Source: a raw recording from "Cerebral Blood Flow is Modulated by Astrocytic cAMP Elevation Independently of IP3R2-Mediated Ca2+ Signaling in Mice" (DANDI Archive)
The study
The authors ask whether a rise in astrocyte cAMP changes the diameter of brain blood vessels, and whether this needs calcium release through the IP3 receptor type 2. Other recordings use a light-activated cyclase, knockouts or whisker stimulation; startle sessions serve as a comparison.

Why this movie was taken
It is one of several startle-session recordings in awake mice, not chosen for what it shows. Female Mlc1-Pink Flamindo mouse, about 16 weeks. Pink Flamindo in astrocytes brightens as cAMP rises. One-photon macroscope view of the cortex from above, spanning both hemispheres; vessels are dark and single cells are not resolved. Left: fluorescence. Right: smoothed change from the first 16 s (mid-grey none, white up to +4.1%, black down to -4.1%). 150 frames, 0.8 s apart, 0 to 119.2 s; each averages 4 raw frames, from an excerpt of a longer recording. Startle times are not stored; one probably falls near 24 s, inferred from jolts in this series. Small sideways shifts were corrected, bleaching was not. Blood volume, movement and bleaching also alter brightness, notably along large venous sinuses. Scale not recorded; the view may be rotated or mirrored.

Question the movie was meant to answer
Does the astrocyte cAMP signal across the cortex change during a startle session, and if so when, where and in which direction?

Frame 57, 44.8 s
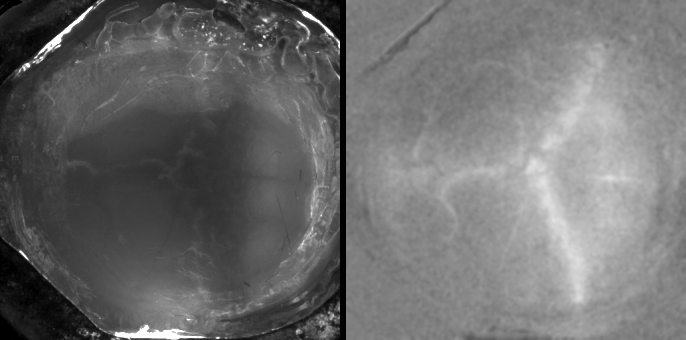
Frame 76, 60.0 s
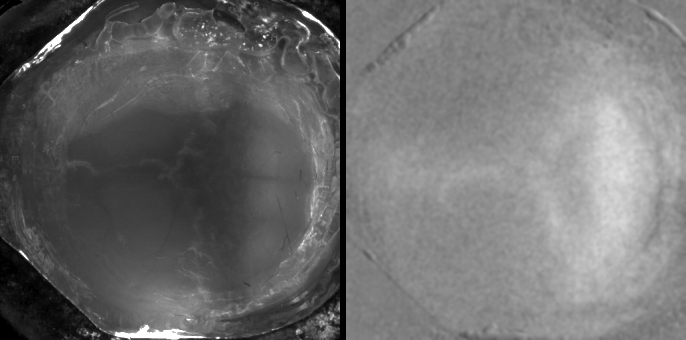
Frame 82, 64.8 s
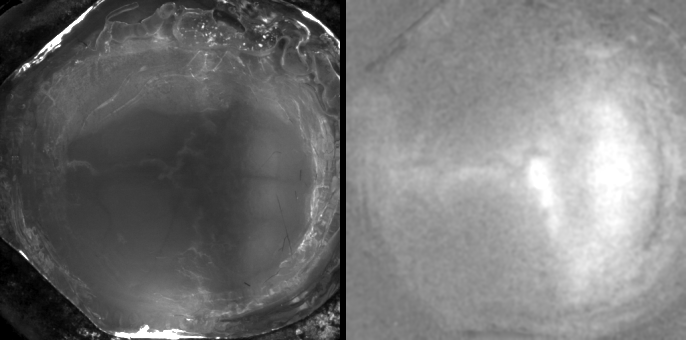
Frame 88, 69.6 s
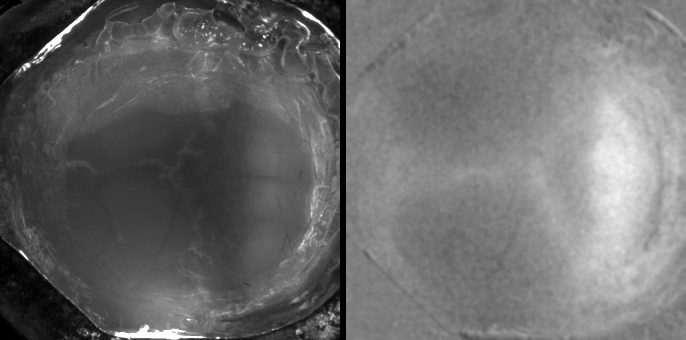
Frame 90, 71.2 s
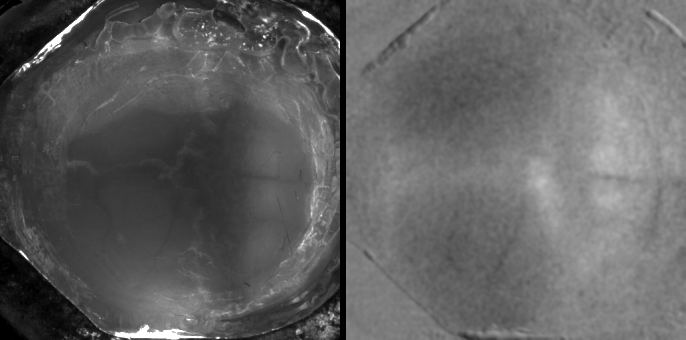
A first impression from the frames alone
The slow signal may add up across successive arousal episodes. Seen: the band is near 2.4% at 60 s, about 2.8% by 83 s after the 68 s jolt, and near 3% at 98 to 103 s, with brief blood-like dips to about 1% at 71.2 s and 2% at 92.8 s. It returns to a level as high or higher after each dip, which favours a persistent component masked by absorbing blood over a signal reset each time. Inference: local glia may integrate repeated noradrenaline release, with phosphodiesterase clearance slower than the interval between episodes, and the shrinking increments may mean saturation. One animal and unknown startle times make this weak, and a slow baseline drift could look similar.

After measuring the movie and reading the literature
Slow brain glow not shown to add up
In all five awake mice examined, a region behind the large veins brightened slowly after a probable startle, but the apparent second step after a later bout of movement in one mouse could be the first response still rising together with shifting blood, and none of three later bouts in two other mice gave a step beyond that.

The tests that would settle this cannot be run here: timed startles, a no-startle session, a haemoglobin channel and a cAMP-insensitive control are all missing. The substitute tests do not support summation, but do not exclude it.

What is seen: after the probable startle near 24 s, a band behind the Y of venous sinuses, probably anterior cerebellum or colliculus (inference), brightens slowly. It does so in 5 of 5 startle movies, by 0.6 to 2.2% at 44-52 s against 0.1 to 0.3% in lateral cortex. How long it lasts varies: by 112-119 s it is 2.2% here but 0.08% in rec_16130214.

In this movie the band averages 2.25% at 52-61 s, 2.72% at 82-90 s and 2.67% at 98-104 s, with dips at 72 and 92.8 s. There is one upward step, not two, and the level then falls to 1.8%. The dips follow lateral cortex, and subtracting it removes the 71 s dip, which fits blood masking a lasting component. Sideways movement and lamp drift are too small to matter.

Does the second episode add? The first response was still climbing when that episode began. A single saturating rise fitted before it forecasts the later levels within 0.1% at the movie's own blood coefficient. Widening the test showed how weak this is: over 15 corrections the 98-104 s residual runs from -0.96 to +0.45%. Three (no correction, rim reference, 10-frame lags) exclude zero on the positive side; twelve include zero. One response suffices under the main correction, yet modest addition remains possible.

The other mice speak against it. After a vigorous episode at 75-80 s in rec_16130215 and one at 54-58 s in rec_16130213, levels fall below the single-response forecast at all blood slopes tried. A third, at 98-105 s, leaves the corrected level at 2.05%. Thus 0 of 3 give a clear step. Two caveats run the other way: a decaying first response could hide a second in rec_16130215, where a two-event fit was preferred, and windows are short. The flat plateau in rec_16130213 shows that persistence needs no repeated events.

Mechanism is untested: noradrenaline, phosphodiesterase and saturation are not measured, and cAMP itself is inferred. One-photon projection mixes blood with sensor light and could contribute to the step; the excerpt hides prior events and later decay. Oe et al. (PMC6981284) already report slow, noradrenaline-integrating astrocyte cAMP, with shrinking responses to repeated shocks and none detectable to air-puff startle. What is left as new is the posterior slow brightening, not its summation. The source paper could not be found to read.

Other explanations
1. Integration across episodes: about 20%. For: corrected level 1.76% to 2.37-2.43%; the residuals listed above; a two-event fit puts the second at 0.35 of the first, naive BIC gain only 3.6 ignoring autocorrelation. In rec_16130215 a two-event fit preferred a second response of 0.27 over a decaying first (BIC gain 19). In rec_16130213, 46-52 to 66-74 s rises +0.22% corrected at slope 1.5 (raw -0.24%), though the first response was still climbing. Against: observed levels fall below the single-response forecast by 0.23-0.71% (rec_16130215) and 0.12-0.43% (rec_16130213, first later episode) at all three blood slopes, with the caveat that this forecast allows no decay. After 98-105 s: 2.05 to 2.05% at slope 1.5, +0.08 at 2. Adding +0.3 or +0.6% to rec_16130215 moved the measured post level from 1.66-1.68 to 1.86-1.93 and 2.05-2.18%, so additions of that size change the measure, but +0.3% over a decay would look flat.
2. Slow blood-volume change throughout: about 15%. For: the result depends on the correction. Against: lateral cortex is back to 0.16% at 98-104 s while the band is 2.67%; the late gain is confined to the band and areas behind it while sinuses dim. Local blood in the band was not measured.
3. Drift, focus or movement: about 5%. Against: flat baseline, tiny shift, tiny off-tissue drift. Axial focus is untested.

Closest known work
Nearest: PMC6981284 (Oe et al. 2020, opened). Same: Pink Flamindo, slow lasting astrocyte cAMP integrating noradrenaline; peak 41.9 s after first foot shock; ten 3-s stimulations gave a small rise. Differs: air-puff startle gave no detectable cAMP; responses to successive shocks shrank (110.9 to 103.5%); two-photon cells in cortex. Left as new: only a slow brightening of a posterior band in startle sessions, cause untested.
PMC7710743 (opened): arousal-linked, noradrenaline-dependent Ca2+ in cerebellar Bergmann glia; probable same tissue, but Ca2+.
PMC12119086 (opened): about 1% GFP changes at locomotion onset, a haemodynamic confound of similar size.
PMC5544736 (abstract only): the sensor.

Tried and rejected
Lateral drift, lamp drift and display clipping (left panel used) do not make the rise. Averaging 4 raw frames cannot create changes lasting tens of seconds. One-photon projection mixes depths and blood with sensor signal and could produce part or all of the step. The 119 s excerpt (raw frames 601-1200 of 7440) hides earlier events and later decay, and a 16 s baseline fixes zero; both limit the claim.
Corrected gain 52-61 to 98-104 s survives other references: sinus +0.58, between +0.74, posterior cortex +0.75, rim +0.36%, and lag models (+0.74, +0.82, +0.98%). So the gain is robust; assigning it to the second episode is not.
My first forecast match proved sensitive to the correction when widened, so it was downgraded. Straight-line extrapolation of the early slope gave overshoot at blood slopes up to 2 but not at 3; not used as a main test.

